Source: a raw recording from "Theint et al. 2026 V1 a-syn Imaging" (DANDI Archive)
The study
Lewy body dementias involve alpha-synuclein aggregates in cortical neurons and impaired visual perception. Thy1-jRGECO1a mice were injected in primary visual cortex (V1) with alpha-synuclein pre-formed fibrils, which seed aggregates, or a control solution, then imaged awake through a cranial window over the following months, at rest and during visual stimulation.

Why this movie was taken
It is one of many recordings collected to compare activity between treatments and over time; it was not chosen for what it shows. Mouse 301, awake and head-fixed, faces a black screen with no visual stimulus, 2 months after injection. The file does not say which injection it got. Upper layers of V1, one imaging plane. Left: jRGECO1a fluorescence, a calcium indicator that brightens when neurons and their processes fire; it does not report aggregates. Right: same field, rise above each pixel's 30th percentile in this clip, black 0% to white +79%; faint flickering grain is photon noise. Pixels 1.1 µm, each panel about 0.4 mm wide. Excerpt of 59.6 s (raw frames 2057-2656 of 3000, 10 per second), 4 averaged per frame, so 0.4 s apart. Sideways motion was aligned; motion in depth remains and bleaching is uncorrected.

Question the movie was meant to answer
Which cells or processes in this field change brightness without visual stimulation, when, how often, and singly or together?

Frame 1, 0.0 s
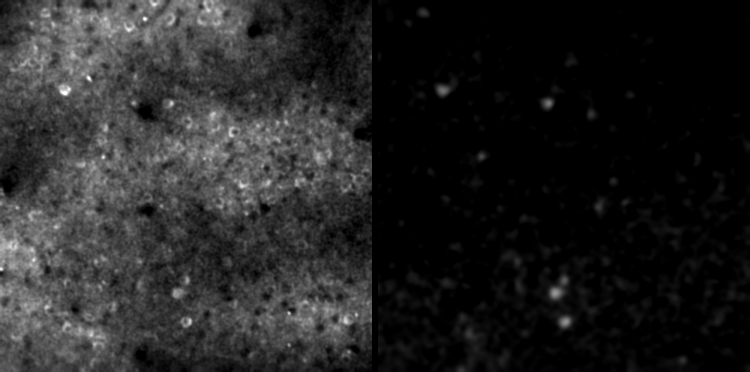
These are mostly excitatory neurons in the upper layers of mouse V1, embedded in a felt of dendrites and axons (neuropil). Many cell bodies appear as rings because jRGECO1a stays largely in the cytoplasm and leaves the nucleus dim; the larger dark gaps are probably blood vessels, and the small dark spots may be nuclei or unlabelled cells. When a neuron spikes, calcium enters through voltage-gated channels and binds the indicator, which brightens quickly and then fades over roughly a second as calcium is cleared, so one transient can stand for several spikes. With only a black screen, firing should come largely from recurrent cortical input and the animal's arousal or movement. The recording asks which cells fire, how often, and whether they fire together, a balance that alpha-synuclein aggregates might disturb, although this mouse's injection is unknown.

At this moment activity is sparse. A handful of cell bodies stand above their own baseline, notably two neighbours low in the field, one toward the upper left and one near the upper middle, while most labelled cells are quiet. Their simultaneous elevation does not yet show coordination, since their onsets precede the clip. The weak, patchy rise across the lower field could be neuropil activity, noise or a small depth shift.

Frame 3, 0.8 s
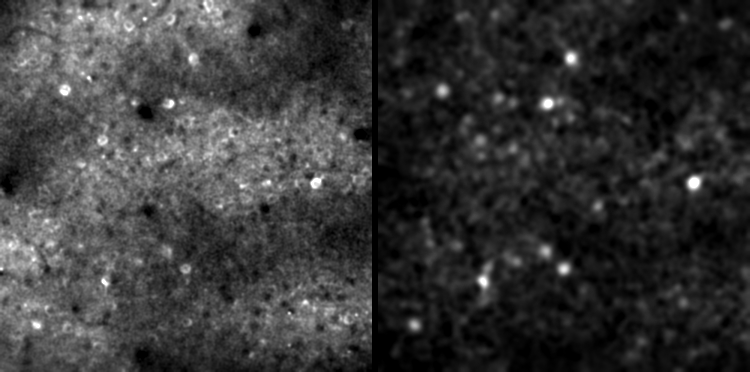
Activity has spread to more neurons, but they fire in a staggered order rather than as one burst. The upper-left cell peaks at 0.4 s and is already fading, while its upper-middle counterpart stays high, perhaps through repeated spiking. A cell above that one and another near the right side begin rising at 0.4 s and are much brighter by 0.8 s. By then three more cell bodies in the lower middle have come on, one with a short bright stalk that is probably a proximal dendrite. The two low neighbours noted earlier do not act as a pair: one is gone by 0.4 s, the other brightens first and is gone by 0.8 s.

The neuropil also rises faintly across most of the field, consistent with shared synaptic input, possibly linked to arousal or movement. But the tissue has also moved in depth: small stable bright spots lose contrast from 0.4 s, and fine dark lines, perhaps vessels, appear at the left, so focus may contribute. The low cells' loss within 0.4 s fits either cause, since jRGECO1a in V1 of other Thy1 mice falls by half in under 0.2 s [PMC6181368].

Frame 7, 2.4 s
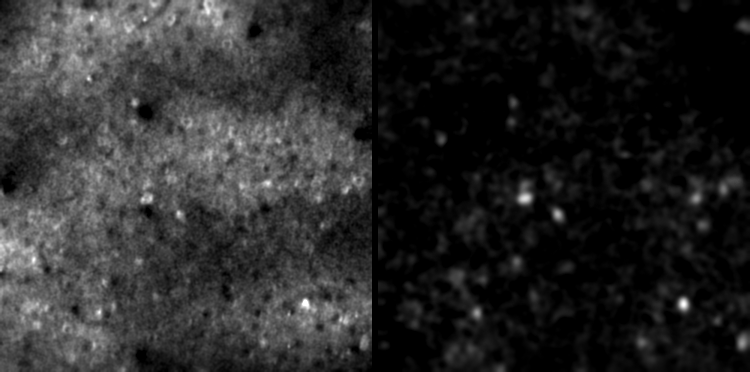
The network begins handing activity to a partly different set of neurons, while the shared neuropil rise peaks near 1.2 s and then subsides. By 1.2 s the two upper-middle cells and the strong right-hand cell have lost about half or more of their rise, an ordinary indicator decay, and they are near baseline by 2.0 s. Two lower-middle cells from 0.8 s stay elevated to 2.0 s, probably through further spiking, so the exchange is incomplete. At 1.2 s a cell near the upper-left edge and several in the lower right are on, the strongest in the lower-right corner, where brightness more than doubles. Another lower-right neuron climbs to a peak at 1.6-2.0 s and is still high at 2.4 s, longer than one brief burst should last, so it probably keeps spiking. A cell beside the central dark gap, probably a vessel, builds steadily from 1.2 s; its neighbour peaks at 2.0 s and is already fading. Adjacent cells therefore fire with different timing.

The falling neuropil may mean that shared input is waning. However, the fine dark lines at the left vanish and nuclei blur by 2.4 s, so the plane has shifted further and the broad dimming may be partly motion.

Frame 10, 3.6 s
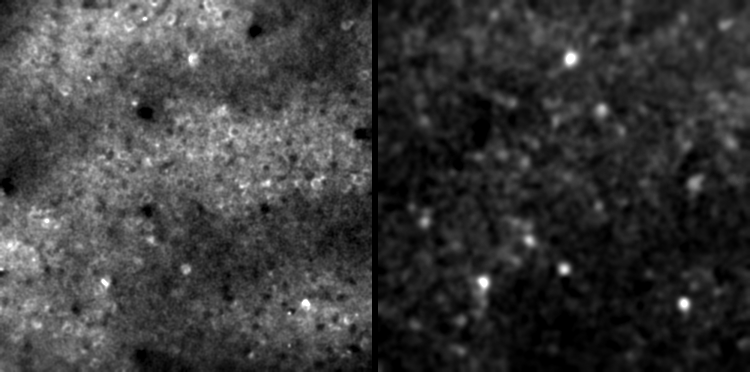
The network passes through a brief lull, then recruits a scattered group again as the shared neuropil signal returns. At 2.8 s most of the field is near baseline; the neighbour of the cell beside the central gap has faded to about a quarter of its peak, while that cell itself is still raised and fades by 3.6 s. Neuropil starts rising again at 3.2 s and is clearly higher by 3.6 s, most evenly across the upper and right parts. With it, an upper-middle neuron, a lower-middle neuron and the lower cell with the stalk rise from 3.2 s and are about double their baseline by 3.6 s. All three were also active at 0.8 s, so part of that group has fired together twice, which hints at a recurring ensemble, but one repeat cannot show it.

The lower-right neuron dips at 2.8 s and brightens again at 3.2 s, probably from renewed spiking on top of residual calcium. Nuclei that were blurred at 2.4 s sharpen at 2.8 s, so a small depth shift could contribute to the dip and to the broad rise, less plausibly to the isolated strong cells.

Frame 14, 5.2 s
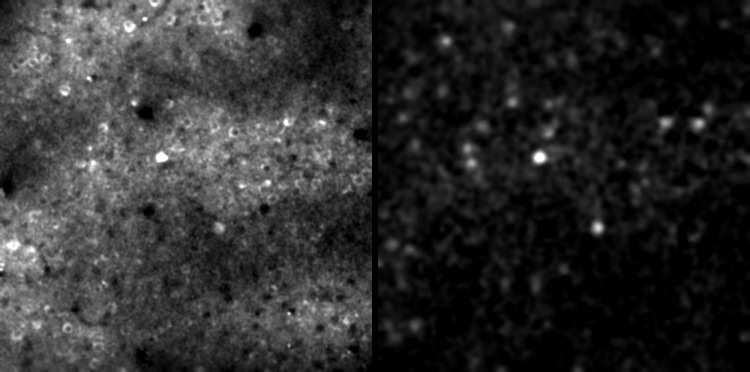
The scattered group and the neuropil stay active together until about 4.4 s, then fade together as other neurons come on. The upper-middle, lower-left and lower-middle cells remain bright from 3.6 to 4.4 s, probably through repeated spiking, and the right-hand neuron and a second lower-middle one join at 4.0 s. All five were also active around 0.8 s, so much of the early group has now fired twice, about 3 s apart. Shared drive would explain this, though the tissue lay at a displaced depth both times, which could favour the same cells. Calcium also rises in short, elongated processes near the lower cells, probably dendrites. The lower-right neuron fades slowly and is still clearly raised at 4.4 s.

By 4.8 s the sustained cells drop together to about 40% of their rise. Isolated transients here fall about as fast, so a joint end of firing plus calcium clearance is enough to explain it. The upper-left neuron from 0.4 s peaks again at 4.8 s. Two other neurons, one above and one below the centre, build from 4.8 to 5.2 s, most likely in spike bursts, while weaker newcomers may partly be cells moving into focus as the plane returns.

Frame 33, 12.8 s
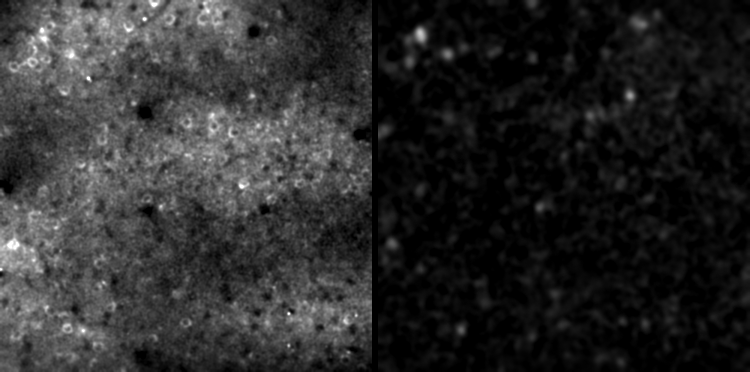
Firing keeps moving through different cells, in strong brief bursts, longer plateaus and one short joint rise. The neuron above the centre decays only partly and is still raised at 6.4 s. A newcomer to its left, already up at 5.2 s, fires again at 6.0-6.4 s and 7.2 s and fades by 8.0 s. Lower-right and lower-middle cells also fire from 6.0 s. The strongest event is a right-edge neuron that more than doubles its brightness at 7.6-8.0 s, when a lower-left neuron and broad neuropil rise too, before activity sinks at 8.8 s.

An upper-middle and a lower-left cell then stay elevated from about 10 to 12 s, which requires continued spiking. During this, at 10.8-11.2 s, the upper-middle neuron is joined by the lower-middle neuron that was active with it at 0.8 and 3.6-4.4 s. The image is well focused here, which makes their pairing more credible.

At 12.0-12.4 s about a dozen cells in the upper field come on together as neuropil rises, including an upper-left cluster; shared input is likely because focus does not change. By 12.8 s most have faded and the cluster is the main remnant.

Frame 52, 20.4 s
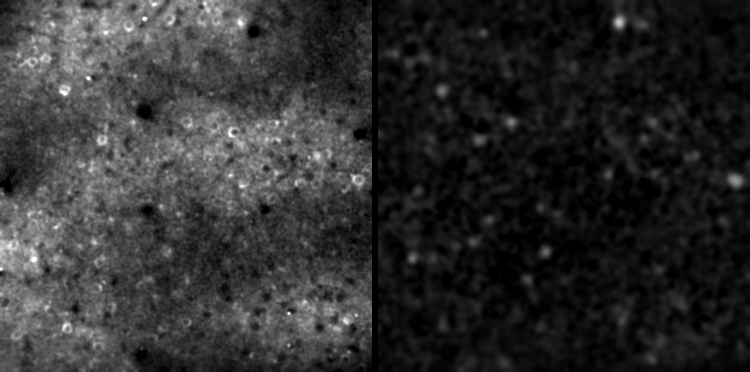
Firing stays sparse and keeps moving between cells, while the shared neuropil signal waxes and wanes. The upper-left cluster has largely faded by 14.0 s, as neuropil brightens across the upper half of the field and one lower-left neuron fires strongly, returning near baseline by 15.2 s. At 14.4 s the upper-middle and lower-middle neurons that fired together at 10.8-11.2 s rise together again, in sharp focus.

Other upper-middle cells follow their own schedule: one doubles its brightness at 16.0 s, a second rises at 16.8 s and a third at 17.6 s, so they probably receive different effective input despite their proximity. A neuron just below the centre fires strongly at 16.8 s. Two small adjacent profiles, cell bodies or processes, rise together at 18.0 s and are gone by 19.2 s. The strongest event is at 18.4 s, when the right-edge neuron that fired at 7.6-8.0 s again more than doubles its brightness.

At 19.2 s a right-hand neuron fires strongly while neuropil is at its lowest, so strong firing does not require a simultaneous broad rise. Another cell near the right edge, active from 16.0 to 17.2 s, is bright again at 20.4 s after a quiet gap, probably a second spike burst.

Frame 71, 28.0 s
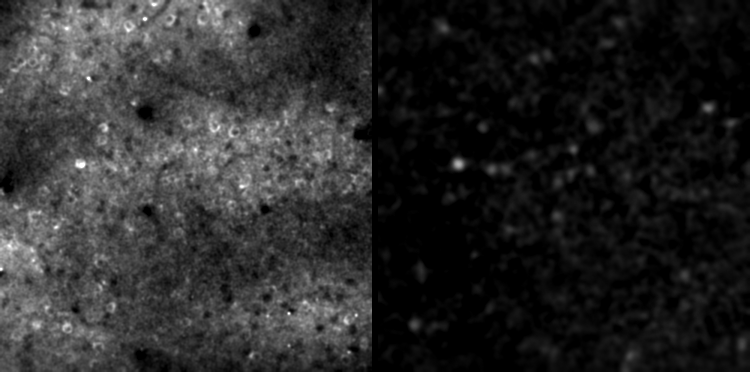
The broad signal stays low for several seconds while single neurons fire in turn, each in strong, brief bursts. At 21.2 s a lower-right neuron nearly doubles its brightness and is fading by 21.6 s, as calcium clearance predicts. Neuropil then stays near its lowest through 24.0 s. A lower-middle neuron fires from 23.2 s and peaks at 23.6 s, when the upper-left neuron that fired at 0.4 and 4.8 s also comes on; that one is the brightest cell at 24.0 s, as the other fades. Strong firing and a broad rise are therefore again separable. At 24.4 s a cell just right of the upper dark gap and one at the right fire.

At 25.6 s neuropil rises across most of the field. A different neuron closer to the left edge fires strongly, together with one in the lower-right corner and a nearby pair of profiles; the upper-left neuron, low at 25.6 s, fires again at 26.0 s. This may reflect shared input or an arousal change, though slightly softer nuclei leave room for a small depth shift.

The right-edge cell active at 16.8 and 20.4 s fires again weakly at 22.4 s and strongly at 26.4-26.8 s. By 28.0 s it has faded and a left-hand neuron has taken over, with weak profiles beside it that could be its process or separate neighbours.

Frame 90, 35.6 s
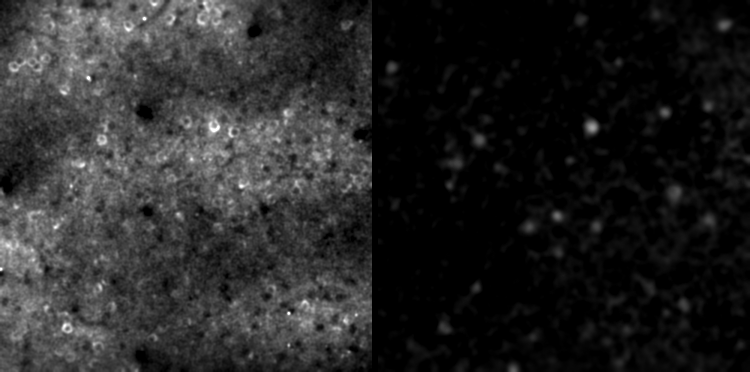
Firing alternates between isolated bursts and brief joint recruitment, clearest at 29.6-30.0 s. The left-hand neuron stays high to 29.2 s, so it was still spiking, and is near baseline by 30.4 s. At 29.6-30.0 s neuropil rises and about nine scattered cells fire, two of them near the left edge, one in the upper middle and one at the right edge, with no change of focus, so shared input is likely. By 30.4 s they are fading and one neuron left of the upper midline dominates.

Several left and lower cells, with one left of centre, then rise at 30.8-31.6 s while neuropil is near its lowest. They precede the right-hand neuron, which becomes the brightest cell at 32.0 s as neuropil returns and is dark by 33.2 s. The broad rise therefore cannot have recruited them all at once.

An upper-left neuron bursts at 33.6 s. A lower-left neuron, bright at 32.0 s and dim at 33.2 s, fires again at 34.4 s with a small profile touching it, possibly its dendrite or a neighbour. At 34.8 s neuropil rises mainly in the lower field as a neuron right of the midline doubles its brightness. By 35.6 s these have faded and an upper-middle neuron, raised since 34.8 s, dominates.

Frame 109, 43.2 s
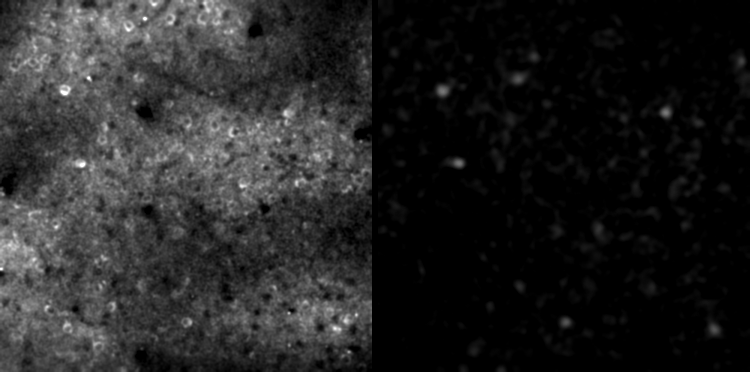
Single neurons fire strongly while neuropil is low, then a broad rise at 40.0 s leaves a local group active in the lower field. The upper-middle neuron stays raised from 34.8 to 37.6 s and brightens at 36.8 s with neuropil near its lowest, so it keeps spiking. It has faded by 38.0 s, when a lower-left neuron fires. At 38.4 s two lower-middle neurons burst, and the upper-left neuron, also active at 24.0 and 26.0 s, is up from 38.4 to 39.2 s.

At 40.0 s neuropil rises across the whole field and scattered cells fire, including the upper-middle neuron again and a strong lower-right one. The upper half then subsides, but at 40.8-41.2 s the lower half stays raised, the lower-right neuron nearly doubles its brightness, and a smaller neighbour and several lower-middle cells join. Focus does not change, so local shared input is more likely than an uneven depth shift.

By 42.0 s these have largely faded and two left-edge cells are active, the upper one more strongly. At 43.2 s the upper-left neuron and a lower-middle cell, both active at 39.2 s, are weakly up again. Two cells repeating together hints at a recurring pairing, but coincidence is equally possible.

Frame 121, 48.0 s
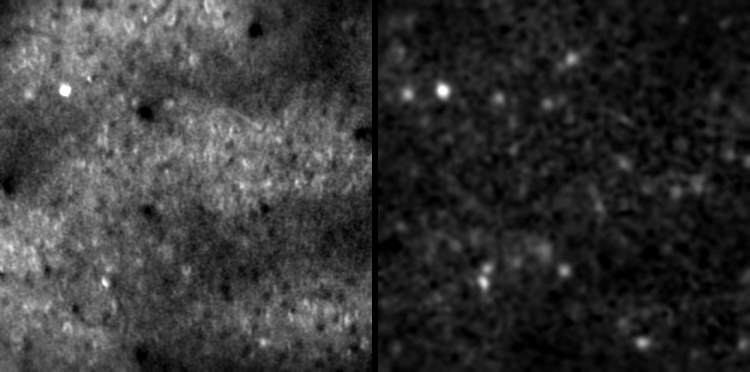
The network keeps recruiting small, changing sets of cells, and the upper-left neuron fires in repeated brief bursts. Neuropil is at its longest low of the clip until about 45.2 s, yet five or so cells fire at 44.4-44.8 s, so local activity continues without the broad signal. Among them, a left-hand neuron, already raised at 43.2 s, peaks with a short stalk beside it, probably its dendrite, and is dark by 46.4 s; two lower-right neurons rise together, and the lower-middle cell is up without the upper-left neuron, which weakens the pairing suggested at 43.2 s.

At 46.0-46.4 s neuropil returns and about seven cells fire, the strongest near the upper-right edge, with the upper-left neuron and one below the upper dark gap among them; this is probably the neuron that burst at 5.2 s. Most are down by 46.8-47.2 s.

At 48.0 s the upper-left neuron is brightest, but rings blur, stable spots lose over a third of their contrast and a thin curved fibre appears, so the brain moved, perhaps with the animal. The broad rise and weaker newcomers are therefore doubtful, although several belong to the group active at 0.8 and 3.6-4.4 s, so either that group or the displaced plane has returned.

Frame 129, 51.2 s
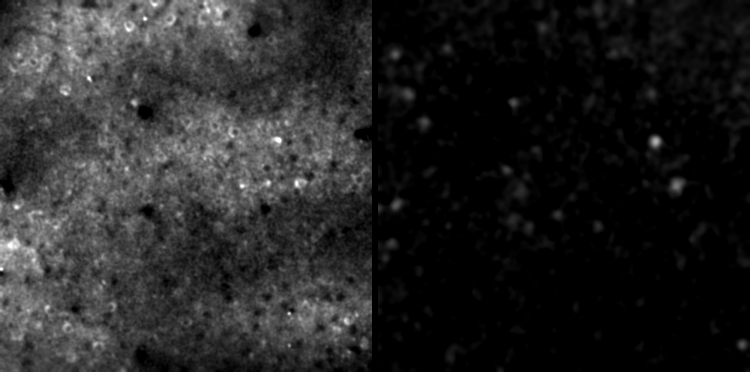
The upper-left neuron sustains its firing and then stops, while a right-hand burst and a broad joint rise follow the movement. The upper-left cell stays bright through 48.8 s, after the thin fibre has gone, weakens at 49.2 s, and is strong again at 50.0-50.4 s, probably from renewed spiking. By 50.8 s it is fading to an ordinary dim-centred ring. Its left-hand neighbour is up with it at 48.0 and 50.0 s but peaks at 50.4 s and remains raised at 50.8 s, so any shared input does not lock their firing.

The lower-left pair and lower-right cell seen at 48.0 s fall to a third or less within 0.4 s, in frames that are still blurred, so they may be a passing section or brief firing. Focus is back at 48.8 s, when two lower-right neurons fire, one more than doubling its brightness. A different left-hand neuron peaks at 49.2 s and fades by 50.0 s.

After a second short shift near 49.6 s, about eleven cells are active at 50.4 s as neuropil surges across the whole field in sharp focus, one of the largest joint events of the minute. By 51.2 s neuropil is very low, yet two right-hand neurons persist, so local firing again outlasts the broad signal.

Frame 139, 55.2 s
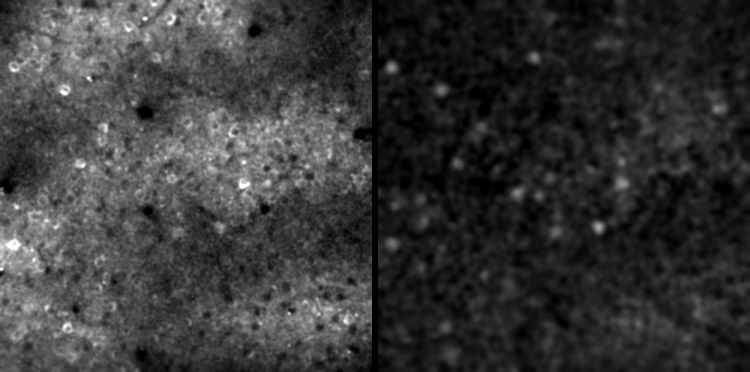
Activity keeps moving between neurons, often in cells close together but firing at different times, and the diffuse signal rises and falls within a second. Of the two right-hand neurons active at 51.2 s, the upper is nearly gone by 52.0 s while the lower persists, then halves by 52.4 s. After this lull, a left-edge neuron fires at 52.8-53.2 s. By 54.0 s it has faded and another just below it is bright, so neighbours again fire in turn.

A cell right of the midline in the lower half nearly doubles its brightness at 53.6 s and peaks at 54.0 s, when an upper right-edge neuron also fires strongly with raised neuropil. Within 0.4 s the neuropil collapses and the first cell falls to about a third, while the right-edge neuron stays bright. Stable bright spots and dark nuclei keep their contrast, so no depth shift is needed: jRGECO1a in other Thy1 mice falls by half in under 0.2 s in V1 cells [PMC6181368], fast enough for a joint pause in firing. By 55.2 s the right-edge neuron is down, the other cell fires again, and a scattered group rises with the neuropil in unchanged focus, so shared input is the likelier cause.

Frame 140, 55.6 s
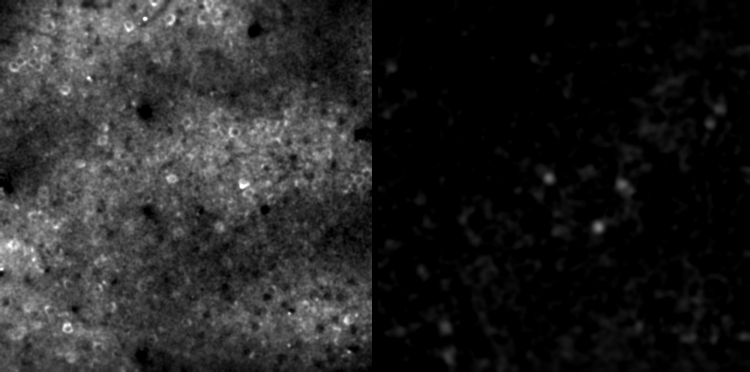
The shared neuropil signal collapses within 0.4 s, leaving a few neurons visibly active. Focus does not explain it: the rings, stable bright spots, dark nuclei and vessels are as sharp as at 55.2 s. jRGECO1a reports such falls quickly, with half-decay under 0.2 s in V1 cells of other Thy1 mice [PMC6181368], so the likelier reading is that firing across the local network paused together and calcium cleared. The upper-left cells and the upper-middle one drop out with it, and one upper-left neuron returns to an ordinary ring with one brighter side. This supports the 55.2 s group rise as real activity.

The cell right of the midline in the lower half keeps most of its rise, as does the neuron above it, so these two probably went on spiking. The small profile just above that neuron falls with the neuropil, so its calcium follows the shared signal rather than its neighbour.

Near the centre, another neuron brightens against the falling background and looks filled, most likely from new spiking, because the surrounding tissue shows no change of plane.

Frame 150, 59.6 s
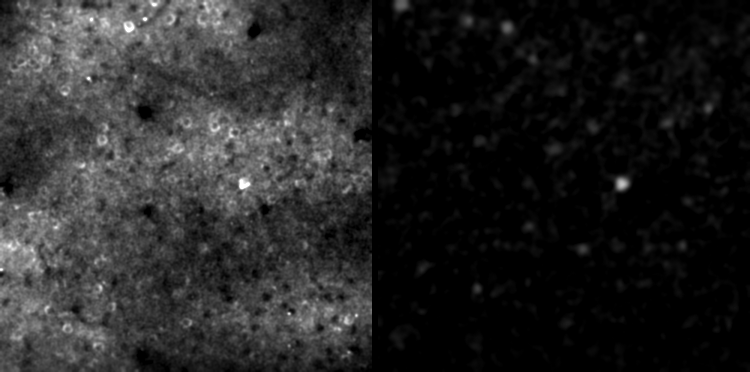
Firing stays sparse and keeps changing hands, and the excerpt ends with a neuron from its recent past firing again. The strongest new burst comes at 56.0 s, when a neuron right of the midline in the lower half doubles its brightness and three cells near it rise; it fades over 0.8 s, as calcium clears. The central neuron from 55.6 s also fades at an ordinary rate. At 56.4 s an upper-left pair rises together, but only its lower member stays up through 57.6 s.

One neuron below the centre becomes the brightest at 56.8 s, with a faint line, possibly a dendrite, toward another active cell above. Both are lost by 57.6 s as neuropil falls and a left-edge neuron, on since 57.2 s, remains bright.

At 58.0-58.4 s a lower-left cluster rises with neuropil confined to the lower field, probably from local shared input since focus holds. A lower-right neuron is still up at 58.8 s despite the changed background, which makes its firing more credible.

At 59.6 s the neuron right of the midline, moderately active at 55.6 s and quiet in between, fires clearly over low neuropil. Its rise began during the broad rise at 58.8-59.2 s, so shared input may have started it.

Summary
With only a black screen, V1 neurons kept firing sparsely, probably through recurrent and arousal-related input. Spiking lets calcium in, jRGECO1a brightens, and the signal fades within about a second; isolated rises here fell to about 44% after 0.4 s. Activity moved between scattered cells, but brief joint rises punctuated it. Several cells active around 0.8 s fired again at 3.6-4.4 s. Further joint rises came at 12.0-12.4, 25.6, 29.6-30.0, 40.0-41.2, 46.0-46.4, 50.4 and 55.2 s. Between them single neurons burst, as at 18.4, 23.6, 28.8 and 56.0 s. An upper-left neuron fired throughout, most continuously from 47.6 to 50.4 s. Neuropil rose and fell with the joint events, possibly with shared input or arousal. The brain moved in depth from about 0.4 to 4.8 s and near 48.0 and 49.6 s; abrupt falls at 54.4 and 55.6 s came in unchanged focus.

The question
Largely answered for this minute. About 150 cell-sized sites rose at least 40% above their surroundings, roughly two transients each, from one to ten; smaller responses are missed. The upper-left neuron had about nine, including 0.4, 4.8, 24.0, 26.0, 38.8, 46.4 and 50.0 s; a cell right of the midline in the lower half had ten. A right-edge neuron fired at 16.0-17.2, 20.4, 22.4 and 26.4 s. Most cells followed their own timing and neighbours often fired apart. Yet together they were co-active more than time-shifted versions of the same traces predict, with up to 13 sites at once, and about 70% of transients peaked while the whole field was brighter than its median. Motion could inflate the earliest joint rises and the one at 48.0 s. Nothing here bears on treatment.

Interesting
1. Two neurons about 0.23 mm apart, in the upper middle and lower middle, rise together at 0.8, 3.6-4.4, 10.8-11.2, 14.4 and 48.0 s. Their traces correlate at 0.81 even without the early and 48.0 s movement, against 0.50 at most after time shifts. Other work finds spontaneous ensembles in V1 lasting weeks [PMC8376248]. I am fairly confident of the pairing in this minute, not of its stability; longer recordings would test it.

2. Neuropil can collapse within 0.4 s while stable spots and nuclei stay sharp (54.4, 55.6 s), so a joint pause in firing is likelier than a depth shift. In other Thy1-jRGECO1a mice half-decay in V1 is under 0.2 s [PMC6181368]. Still, single cells fire with low neuropil (19.2, 23.6, 36.8, 44.4 s), so local drive is partly independent. Pupil and running records would help identify the shared source.

3. Small bright spots, such as one at upper left and one at lower right, persist throughout and hardly follow the neuropil. They may be lysosomal indicator, seen in jRGECO1a neurons [PMC4846379] and these mice [PMC6181368], or lipofuscin. I am confident they are stable, not of their identity; lysosomal staining would help. They should not be read as aggregates.

